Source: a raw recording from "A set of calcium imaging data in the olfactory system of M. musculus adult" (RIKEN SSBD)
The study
Two-photon GCaMP imaging in living adult mice of sensory neurons, their axon terminals in glomeruli, and mitral/tufted cells, comparing activity during nasal airflow (natural breathing, artificial sniffing or continuous flow) and odors at several dilutions.

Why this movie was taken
One recording of many, with benzaldehyde 1:1000 under continuous airflow instead of sniff pulses; a companion uses periodic airflow, one artificial sniff per 0.6 s. The cells are inferred to be mitral/tufted cells (dendrites in glomeruli). GCaMP variant and genotype are not recorded. Both panels show the same 509 x 24 µm strip, 0.66 µm per pixel. Top: gray fluorescence, fixed contrast, lightly smoothed. Bottom: dF/F against the mean of 41-46 s, blurred 4 µm: black no change, red +30%, yellow +80%, white +150% or more, blue -25%, cyan -50%. 188 frames, 0.106 s apart, each the mean of 3 scans; 41.0-60.8 s of a 315 s recording. Odor onset, first of six, is inferred at about 48 s; its end is unknown and it may be pulsed. No motion or bleaching correction; detector offset not subtracted.

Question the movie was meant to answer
Does fluorescence change around odor presentation under continuous airflow, and if so where, when and with what time course?

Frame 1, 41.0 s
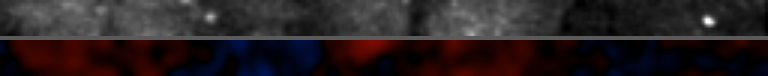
Glomeruli in the mouse olfactory bulb are where sensory axons carrying one odorant receptor type contact the dendritic tufts of their own mitral and tufted cells. Here GCaMP, inferred to be in those output cells, brightens as calcium enters through voltage-gated channels and glutamate receptors, so it reports dendritic activity rather than individual spikes. Local interneurons, not labelled as far as is known, normally restrain the tufts and the sensory terminals.

In other work, each sniff delivers odor and also mechanically stimulates some sensory neurons, giving the bulb a rhythmic drive. Continuous airflow removes that pulsing, so the experiment asks which glomeruli benzaldehyde recruits, and whether their response persists, adapts or turns to suppression without it.

The system is now at rest, about 7 s before the inferred odor onset. Several broad patches of dendritic neuropil, probably individual glomeruli, are separated by darker gaps; a small, very bright spot in the dim region may be a cell body or a dendrite in cross-section. Several bright patches sit slightly above their baseline mean, while a dimmer one between them sits slightly below. Because these deviations follow patch outlines, they probably include spontaneous, glomerulus-specific activity, although one frame cannot exclude slight tissue movement.

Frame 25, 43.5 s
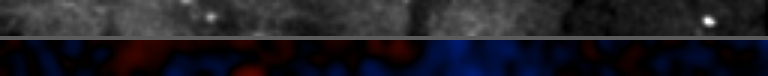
The glomeruli are spontaneously active before odor, each on its own schedule. The glomerulus right of the dark gap rises first, about 10% above its mean from 41.4 to 41.8 s while its neighbours stay near or below theirs, then drops back. The leftmost patch stays mostly above its mean until 42.5 s, then falls just as its neighbours rise. At 42.7 s most of the other bright patches brighten together, by about 5-10% on average and locally nearly +30%, and most drop back within roughly 0.4 s. Only the second patch from the left remains raised at 43.1 s, ending sharply at its border. The dim region with the bright spot barely changes.

Neighbours moving in opposite directions, and a bright spot that holds its position, strengthen the case for real calcium activity over tissue movement. In slices, external tufted cells burst rhythmically and are synchronised within a glomerulus by gap junctions and shared glutamate. Similar bursting probably contributes here, with shared input possibly behind the 42.7 s event. Because the reference mean includes these bursts, dips below it probably mark pauses between bursts rather than active suppression.

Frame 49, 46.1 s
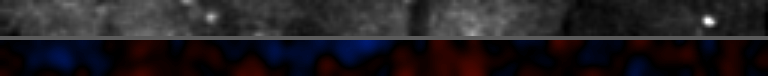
The bulb stays in its resting state, with no progressive recruitment of glomeruli before the inferred odor onset. The clearest change comes at 43.6-43.9 s, when the dimmer patch between the second glomerulus and the one left of the dark gap rises to about +10%, while the leftmost glomerulus and the one right of the gap dip to about -10%. Neighbouring tufts are therefore bursting and pausing at the same moment. The glomerulus right of the gap then stays mostly a few percent below its mean until 44.9 s, probably a long spontaneous pause. The second glomerulus only dips repeatedly to about -5%, touching its mean in between. At 44.8 s most of the bright glomeruli dip slightly together, but the leftmost and the dimmer patch rise at 45.2 s. The glomerulus just left of the gap peaks at about +10% at 45.7 s, higher locally, and is back at its mean by 46.1 s.

These reversals take only 0.1-0.3 s, yet a compact spot beside the second glomerulus varies by no more than about 5% and does not move, so quick calcium changes explain them better than tissue movement. An odor response would need to outlast or exceed these fluctuations.

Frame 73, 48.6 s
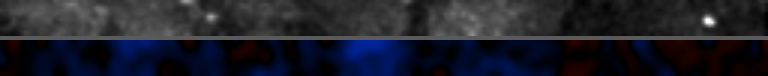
The output dendrites show no clear odor-evoked excitation yet, about 0.6 s after the inferred onset. No glomerulus rises and stays up; by 48.6 s most bright ones sit at or slightly below their mean. Delivery delay or an error in the inferred onset could explain this, as could weak drive from benzaldehyde at this dilution.

The liveliest tufts are in the dimmer patch between the second glomerulus and the one left of the dark gap, which flares to about +15% at 46.6, 47.5 and 47.9-48.0 s and then returns to its mean. Flares of equal size before and at the inferred onset look like intermittent spontaneous bursting rather than an odor response. The glomerulus just left of the gap sits slightly below its mean from 47.8 s and reaches about -10% at 48.6 s. This is within its resting range, so it is probably a spontaneous pause, and only a weak candidate for odor-driven suppression. The second glomerulus is raised by 5-8% around 47.0 s and a few percent low from 48.3 s.

The glomerulus right of the gap swings between about -10% and +10%, while a compact spot beside the second glomerulus stays steady, so these swings are probably spontaneous bursts and pauses rather than movement.

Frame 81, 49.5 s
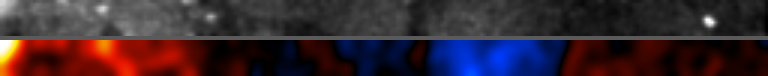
Benzaldehyde has probably now recruited part of the bulb, about 1.4 s after the inferred onset. Calcium rises first at 49.4 s in dendrites at the extreme left edge, probably belonging to a glomerulus mostly outside the strip. By 49.5 s these reach about +140%, and the two leftmost glomeruli, still mostly below their means one frame earlier, rise by 15-20% on average and locally to about +30%. A small spot between them, perhaps a dendrite or cell body, rises further. This speed fits sensory glutamate release depolarising the tufts, although out-of-focus light from the edge could add to the broad rise.

The glomerulus right of the gap dips to about -10% at 48.7-48.8 s, rebounds slightly at 49.0 s, then falls again to -8% at 49.3 s, -13% at 49.4 s and -16% at 49.5 s, locally beyond -20%, within sharp borders. The second fall starts no later than the first excitation seen here, so if activated glomeruli are suppressing it through interneurons, they may lie outside the strip. It must outlast its earlier dip to count. The glomerulus left of the gap has returned near its mean, weakening my earlier suppression candidate.

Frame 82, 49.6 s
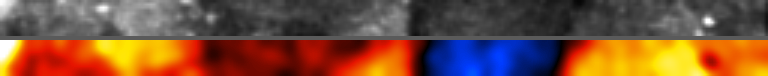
Benzaldehyde now appears to be recruiting several glomeruli within about 0.2 s. The second glomerulus from the left climbs to about +60%, locally +80%, and the glomerulus left of the gap reaches roughly +55% on its gap side. The dim region around the bright spot, barely above its mean at 49.5 s, jumps to about +70%, so it probably holds tufts that were quiet at rest. Out-of-focus light from the left edge cannot explain a rise more than 350 µm away. Staggered onsets probably reflect differences in receptor sensitivity or in how quickly sensory input drives each tuft to burst.

The original bright spot rises much less than the neuropil around it, while a small neighbour brightens sharply, perhaps another dendrite or cell body joining in.

The glomerulus right of the gap stays near -15%, locally -25%, with sharp borders while both its neighbours rise. This strengthens the case for suppression and makes uniform tissue movement less likely. In other work, suppressed calcium in these cells nearly always came with reduced glutamate release onto them (PMC8059884), so weaker sensory input may explain it better than direct inhibition of the tufts.

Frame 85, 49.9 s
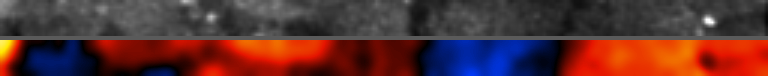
The first odor-associated burst is already ending, glomerulus by glomerulus. The dim region peaks at 49.7 s near +110%, locally +150%, then falls to about +40% by 49.9 s. The second glomerulus from the left drops from about +60% to +10%, and the leftmost slips slightly below its mean. Between the second glomerulus and the one left of the gap, a tuft region with a curved border joins only at 49.7 s, at about +65%, and still holds about +40%.

This staggered rise and fall fits brief tuft bursts, probably curtailed by interneuron feedback onto tufts or sensory terminals. Pulsed odor delivery could also end them, so continuous airflow alone need not mean sustained drive. The falls are fast, but a compact spot between the second glomerulus and the curved border does not dim with them, and the tissue does not shift sideways, so movement is unlikely to be the cause.

The glomerulus right of the gap has stayed 10-15% below its mean for about 0.5 s, outlasting its neighbours' peaks. Its fine structure dims in proportion without blurring, as expected if calcium falls throughout its tufts, which strengthens the suppression reading.

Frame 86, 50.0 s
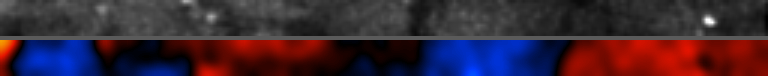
The glomeruli are moving from the first odor-associated burst into a quieter phase, and the leftmost one now drops below its resting level, from slightly under its mean to about -15%, locally -20%. Decay of GCaMP after a burst would only return it to rest, so the undershoot suggests that tonic calcium entry has paused, probably through interneuron feedback or a post-burst refractory period in the tufts. Its spontaneous pauses came close to this depth before odor, so it must last to count.

The second glomerulus also slips slightly below its mean. The late-joining tuft region with the curved border falls from about +40% to +20%, and the dim region from about +40% to +20%, a slower fall than just after its peak. Residual calcium or GCaMP decay probably explains that tail.

Nearly all the bright regions fall together, as they would if one shared drive had stopped. The glomerulus right of the gap stays near -15%, still consistent with suppression.

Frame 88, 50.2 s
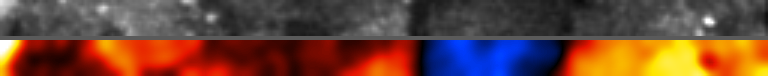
A second burst sweeps through the recruited dendrites, ending the quiet phase after only about 0.2 s. Calcium is still low or falling at 50.1 s, then rises within one frame: to about +140% at the left edge, +35-40% in the second glomerulus, +70% in the dim region and +40% in part of the glomerulus left of the gap. The participants largely match the first burst, including the small neighbour of the bright spot, but they start more nearly together. The tuft region with the curved border barely rises, as it initially did before.

The bursts start about 0.6-0.7 s apart without sniff-driven airflow, so renewed sensory input, perhaps from pulsed odor, or intrinsic tuft bursting could reset them. Two bursts do not establish a rhythm.

The leftmost glomerulus returns to about +10%, so its undershoot was probably a pause. The glomerulus right of the gap stays near -15 to -20%, further supporting selective suppression of its tufts or reduced input to them.

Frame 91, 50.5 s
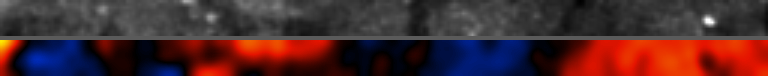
The second burst ends in much the same order as the first, so each glomerulus probably has its own latency within a shared drive. The dim region peaks at 50.3 s near +90%, less than in the first burst, then falls to about +30% by 50.5 s. The tuft region with the curved border again joins about one frame late, reaching roughly +40% at 50.4 s and holding near +35% while the second glomerulus and the one left of the gap fall to about their means. Weaker sensory input or slower recruitment of its tufted cells could explain this delay. The lag repeats while fixed landmarks stay in place, which makes movement an unlikely cause.

The leftmost glomerulus again drops below its mean, to about -10%, suggesting that a pause follows each burst, through interneuron feedback or tuft refractoriness. The glomerulus right of the gap stayed suppressed through both bursts, about 1 s, but now begins to recover, from about -17% to -7%, most clearly on its side nearest the dim region.

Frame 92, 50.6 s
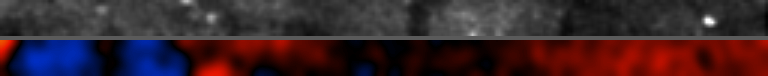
The recruited glomeruli enter another pause after the second burst, while the suppressed one returns to rest. The second glomerulus from the left falls from near its mean to about -10%, locally -15%, within its own borders, joining the still-lowered leftmost at about -13%. It only slipped slightly below its mean after the first burst, so this deeper drop probably reflects stronger interneuron feedback or tuft refractoriness. Calcium also falls in the dim region, from about +30% to +15%, and in the late-joining tufts with the curved border, from about +35% to +15%, while a small spot beside the second glomerulus stays near +25%.

The glomerulus right of the gap recovers from about -7% to slightly above its mean, ending a suppression of just over 1 s. Its rise while the others fall argues against uniform movement. Fading inhibition or returning sensory input could release it, but it stayed low through the first quiet phase, so its recovery does not simply follow its neighbours' bursts.

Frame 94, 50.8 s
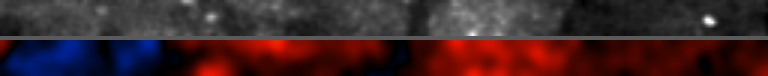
The glomerulus right of the gap does not stop at rest but swings from suppression into excitation. Its calcium climbs from +5% at 50.6 s to roughly +13% at 50.7 s and +20% at 50.8 s, locally near +30%, across most of its width and up to its borders. Release from inhibition probably lets its tufts fire a rebound burst, or delayed sensory input may be reaching them. It reversed sign before odor too, but its resting rises never exceeded about +12%, so a spontaneous burst is now less likely.

Its neighbours do not share the rise: the dim region decays further, from about +15% to +7%, and the two leftmost glomeruli stay below their means, though their pauses ease to about -9% and -4%. This argues against light spread or uniform movement.

The late-joining tufts with the curved border, near +12% at 50.7 s, rise to about +20% by 50.8 s, and +30% in places. With no matching rise at the left edge, this is not yet a third shared burst.

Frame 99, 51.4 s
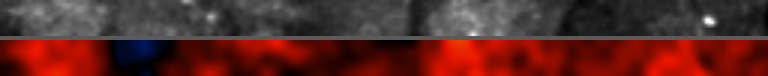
The output dendrites are shifting from brief shared bursts to slower, glomerulus-specific activity. The leftmost glomerulus climbs from about -9% at 50.8 s to slightly above its mean at 51.0 s, then to about +25% by 51.4 s, ending sharply at its border. The second glomerulus only regains its mean. Tufts in the leftmost probably escaped inhibition or refractoriness first, so the two, which paused together, recover independently.

The glomerulus right of the gap holds about +20-30%, locally higher, for roughly 0.6 s. This plateau outlasts the earlier bursts, so a brief rebound burst now explains it less well than prolonged disinhibition or delayed sensory drive. In the dim region, the neuropil also rises gradually, from about +7% to +20%, and nearer +30% beside the bright spot, unlike its earlier one-frame jumps.

No third shared burst appears, although a 0.6-0.7 s rhythm would have put one near 50.9 s, which argues against a regular cycle. Slow axial drift could contribute a little, but the second glomerulus's different course argues against uniform movement.

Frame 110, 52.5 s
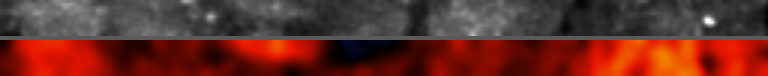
The bulb's largest ongoing response is now a sustained one, in the dim region around the bright spot. Its neuropil climbs from about +20% at 51.4 s to +30% by 52.0 s and +40% by 52.5 s, reaching about +50% along oblique strands, probably dendrites. The bright spot again changes far less. This gradual rise and hold, unlike its earlier brief bursts, fits asynchronous firing under persistent sensory drive, so benzaldehyde may be maintaining this response without sniff-like pulses. In other work, many odor responses likewise ride on a tonic glutamate increase that does not follow breathing (PMC8059884). Slow axial drift could add a few percent, but the resting dim region never varied by more than about 5%.

The leftmost glomerulus stays near +30%, while the second rises above its mean to about +10-15% from 52.1 s, probably as inhibition or refractoriness fades. The glomerulus right of the gap fluctuates between about +20% and +30%, then drops to near +15% at 52.5 s while the dim region stays high. Its excitation is therefore not tied to its neighbour's, though a single low frame does not establish its end.

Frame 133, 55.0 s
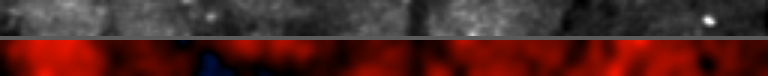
The sustained phase of the response starts to fade, most clearly in the dim region. Its neuropil holds near +40% until about 53.4 s and +35% until 54.1 s, with strands near +50%, then falls to about +27% at 54.6 s and +18% at 55.0 s. A roughly 2 s plateau with a gradual decline suits persistent drive that then weakens, through sensory adaptation, growing inhibition or the end of odor delivery, which this recording cannot separate.

The leftmost glomerulus peaks near +40% at 53.6 s and again at 54.8 s, while the dim region is already falling, then eases to about +25%, so it follows its own time course. The glomerulus right of the gap returns to +20-30% from 52.9 to 54.4 s, so its drop at 52.5 s was only a fluctuation, then sags to about +15%. This glomerulus, suppressed at first, now has a lasting, modest excitation.

The second glomerulus stays mostly within 10-15% above rest, rising to nearly +20% around 53.7 s. The late-joining tufts swing between about +10% and +45% within a few tenths of a second, so their activity is probably intermittent bursting.

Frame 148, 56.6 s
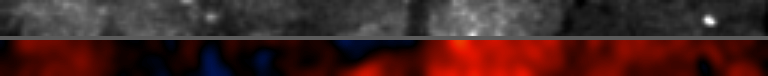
Activity passes from the leftmost glomerulus to the one right of the gap, while the dim region keeps fading. Calcium in the leftmost builds to about +35% by 55.8 s, drops to +20% at 56.0 s and reaches near +10% by 56.6 s. The glomerulus right of the gap sags to about +10% at 55.5-55.8 s, then rises to about +20% at 56.0 s and +23% by 56.6 s, across most of its width and up to its border with the gap.

Opposite changes at nearly the same moment could reflect interneurons relaying inhibition between glomeruli, or independent tuft bursting. One such exchange cannot separate these. This resurgence shows that activity in the glomerulus right of the gap is waxing and waning, not a steady plateau.

The dim region slips from about +20-25% to +12%, consistent with adaptation or waning odor drive. The late-joining tufts hold near +20-30% until 56.0 s, then return close to rest, while the second glomerulus stays slightly above its mean.

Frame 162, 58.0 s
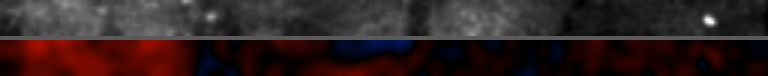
The odor-associated response is fading unevenly, and the bulb has not yet returned to its resting pattern. Calcium in the glomerulus right of the gap falls from about +23% to +10% by 56.8 s, recovers to about +20% at 57.5 s, then returns to roughly its mean by 58.0 s. Its excitation therefore probably comes as repeated tuft bursts.

The leftmost glomerulus fluctuates between about +10% and +20% throughout, with no consistent relation to those bursts, which weakens my earlier suggestion that these two inhibit each other. It is still near +14% at 58.0 s, when the second glomerulus also climbs from near its mean to about +12%. The late-joining tufts reach roughly +30% at 57.2 s, then drop back, so their activity remains intermittent.

The dim region slips from about +12% to near its resting level, probably through sensory adaptation or waning odor. The leftmost glomerulus, and most peaks of the one right of the gap and the late-joining tufts, exceed anything they reached before odor, so some odor drive or an after-effect of it probably persists.

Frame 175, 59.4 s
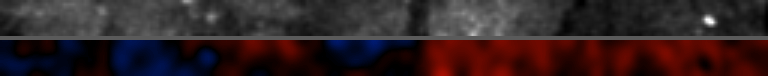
Activity again differs between the left glomeruli and those right of the gap, so the bulb is fluctuating rather than settling smoothly to rest. The leftmost glomerulus reaches about +20% at 58.1 s, sags to about +5% at 58.5-58.7 s, recovers to nearly +20% at 59.0 s, then falls to its mean by 59.4 s. The second glomerulus briefly rejoins it at 58.8 s, then slips a few percent below its mean. Their separate courses suggest independently paced tuft bursts and pauses.

The glomerulus right of the gap and the dim region rise together to about +10% at 58.3-58.5 s, sag at 58.8 s, then reach about +10% by 59.4 s. Shared input could couple them, but so could tissue tilt, since the left side is then falling. This partial recovery means the dim region's decline was not a simple one-way fade.

The late-joining tufts reach about +25% at 58.8 s but are near their mean by 59.0 s, another brief burst. The leftmost and late-joining peaks exceed their largest resting rises, and the dim region, almost flat before odor, still averages several percent up. Activity is therefore not fully back to baseline, although whether odor still drives it is uncertain.

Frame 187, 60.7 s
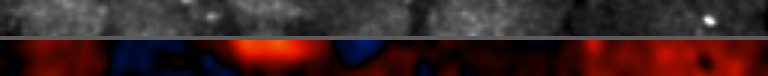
The bulb ends this stretch still active, with the late-joining tufts behind the curved border now leading on their own. Their calcium builds from about +10% at 60.1 s to +20-25% at 60.3-60.5 s and +34% at 60.7 s, locally above +40%. This is about half their first odor burst and approaches their second, but is twice their largest resting rise. With no matching rise at the left edge or in the second glomerulus, these tufts probably burst independently rather than follow the shared drive, though pulsed or lingering odor could contribute.

The leftmost glomerulus jumps from near rest to about +20% at 59.6 s, holds until 60.1 s, then drops to about +10%. That half-second plateau is larger and longer than its bursts before odor. The second glomerulus rises only briefly at 60.5 s.

The dim region fluctuates up to about +15% by 60.7 s, while the glomerulus right of the gap returns near its mean, weakening the shared input I proposed. The dim region's renewed calcium also argues against irreversible adaptation, but axial drift remains possible.

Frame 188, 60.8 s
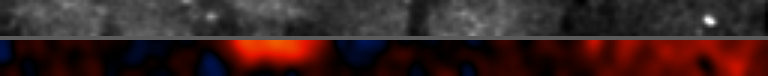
The output dendrites change little in this last 0.1 s. The late-joining tufts stay near +35%, locally +45%, within the same borders, so their high calcium is not a one-frame flicker, and the dim region holds at about +13%. The leftmost glomerulus slips from about +10% to near its mean and the second rises from slightly below its mean to about rest, both within their usual fluctuations. Tufts in different glomeruli are therefore probably still paced separately, although the late-joining group could be receiving lingering odor.

Over the whole stretch, calcium did change after the inferred onset under continuous airflow: two brief staggered bursts, suppression of just over 1 s right of the gap, then a plateau of roughly 2 s in the dim region that faded, with modest, fluctuating excitation outlasting it. Sniff-like pulses were thus probably not needed for a sustained response. With one presentation and uncertain odor timing, repeats must show which parts are odor-driven.

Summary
In olfactory glomeruli, sensory axons excite the dendritic tufts of mitral and tufted cells, while local interneurons restrain both. GCaMP, inferred to be in these output cells, reports the tufts' calcium. From 41.0 to about 49 s, glomeruli fluctuated separately, averaging within about 15% of their means, and the dim region within 5%. At 49.4-49.7 s, dendrites at the left edge, the left glomeruli and the dim region around the bright spot burst in staggered order. A second burst followed at 50.2-50.4 s, and the two leftmost glomeruli then paused about 10% below rest (50.6 s). The glomerulus right of the dark gap was instead suppressed by about 15% (locally 25%) from 49.4 s, recovered by 50.6 s and became excited by 20-30%. Activity then slowed: the dim region held about +35-40% from 52.0 to 54 s, with strands near +50%, and faded close to rest by 58.0 s, while the leftmost glomerulus rose to +40% and waned. After 56.6 s the leftmost glomerulus and the one right of the gap still averaged about 10% above rest. At 60.8 s the late-joining tufts stood at +35% and the dim region at +13%. Interneuron inhibition, changing sensory input and tuft bursting probably shape these patterns, but none was measured.

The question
Partly answered. Fluorescence changes about 1.4 s after the inferred onset, and the changes differ between glomeruli. Frames at 49.5-49.7 s show the first burst, locally reaching +150%, with suppression right of the gap; 50.2-50.4 s shows the second burst. Frames at 52.0-54.1 s show the dim region's plateau, which is fading at 55.0 s. The response is therefore partly transient, partly sustained and partly biphasic, so sniff-like pulses are probably not required. The companion recording of the same field agrees. Under periodic airflow most glomeruli swing with every 0.6 s sniff, even at rest, a rhythm missing here; its odor response has one burst, a similar early suppression right of the gap and a larger, nearly unpulsed plateau in the dim region. The movie cannot show that benzaldehyde caused each component: it holds one presentation, and odor timing is uncertain and possibly pulsed. Landmarks shift sideways by less than 1 µm, so movement is a minor worry, but slow focus drift of a few percent is possible. Unsubtracted detector offset makes the percentages too small, most of all in the dim region. Late activity exceeds the resting fluctuations in several glomeruli, but whether odor still drives it is unknown.

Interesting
1. The glomerulus right of the gap switches from just over 1 s of suppression to excitation while its neighbours behave differently. Its fall starts no later than the first burst in the strip. Lateral inhibition could be responsible, but in other work suppressed calcium in these cells nearly always came with reduced glutamate input (PMC8059884), so a drop in sensory release followed by delayed drive is at least as likely. Confidence is high for the sequence, low for the mechanism. Image glutamate or sensory terminals in the same glomerulus, and block GABA receptors locally.

2. Two bursts about 0.6-0.7 s apart share much of their order, with the curved-border tufts late both times and late again in the companion's single burst. Each glomerulus probably has its own latency within a shared drive. Confidence is high for the lag, low for intrinsic rhythm, since no third burst followed and pulsed odor could repeat it. Record valve timing and respiration, and compare all six presentations.

3. The dim region is quiet at rest and barely follows sniffs in the companion, yet shows the strongest plateau, while its bright spot barely changes. Its tufts may have little airflow-driven input but strong benzaldehyde drive; the spot could be an unresponsive or saturated cell. Confidence is moderate. Test a dilution series, a structural marker and volumetric imaging.

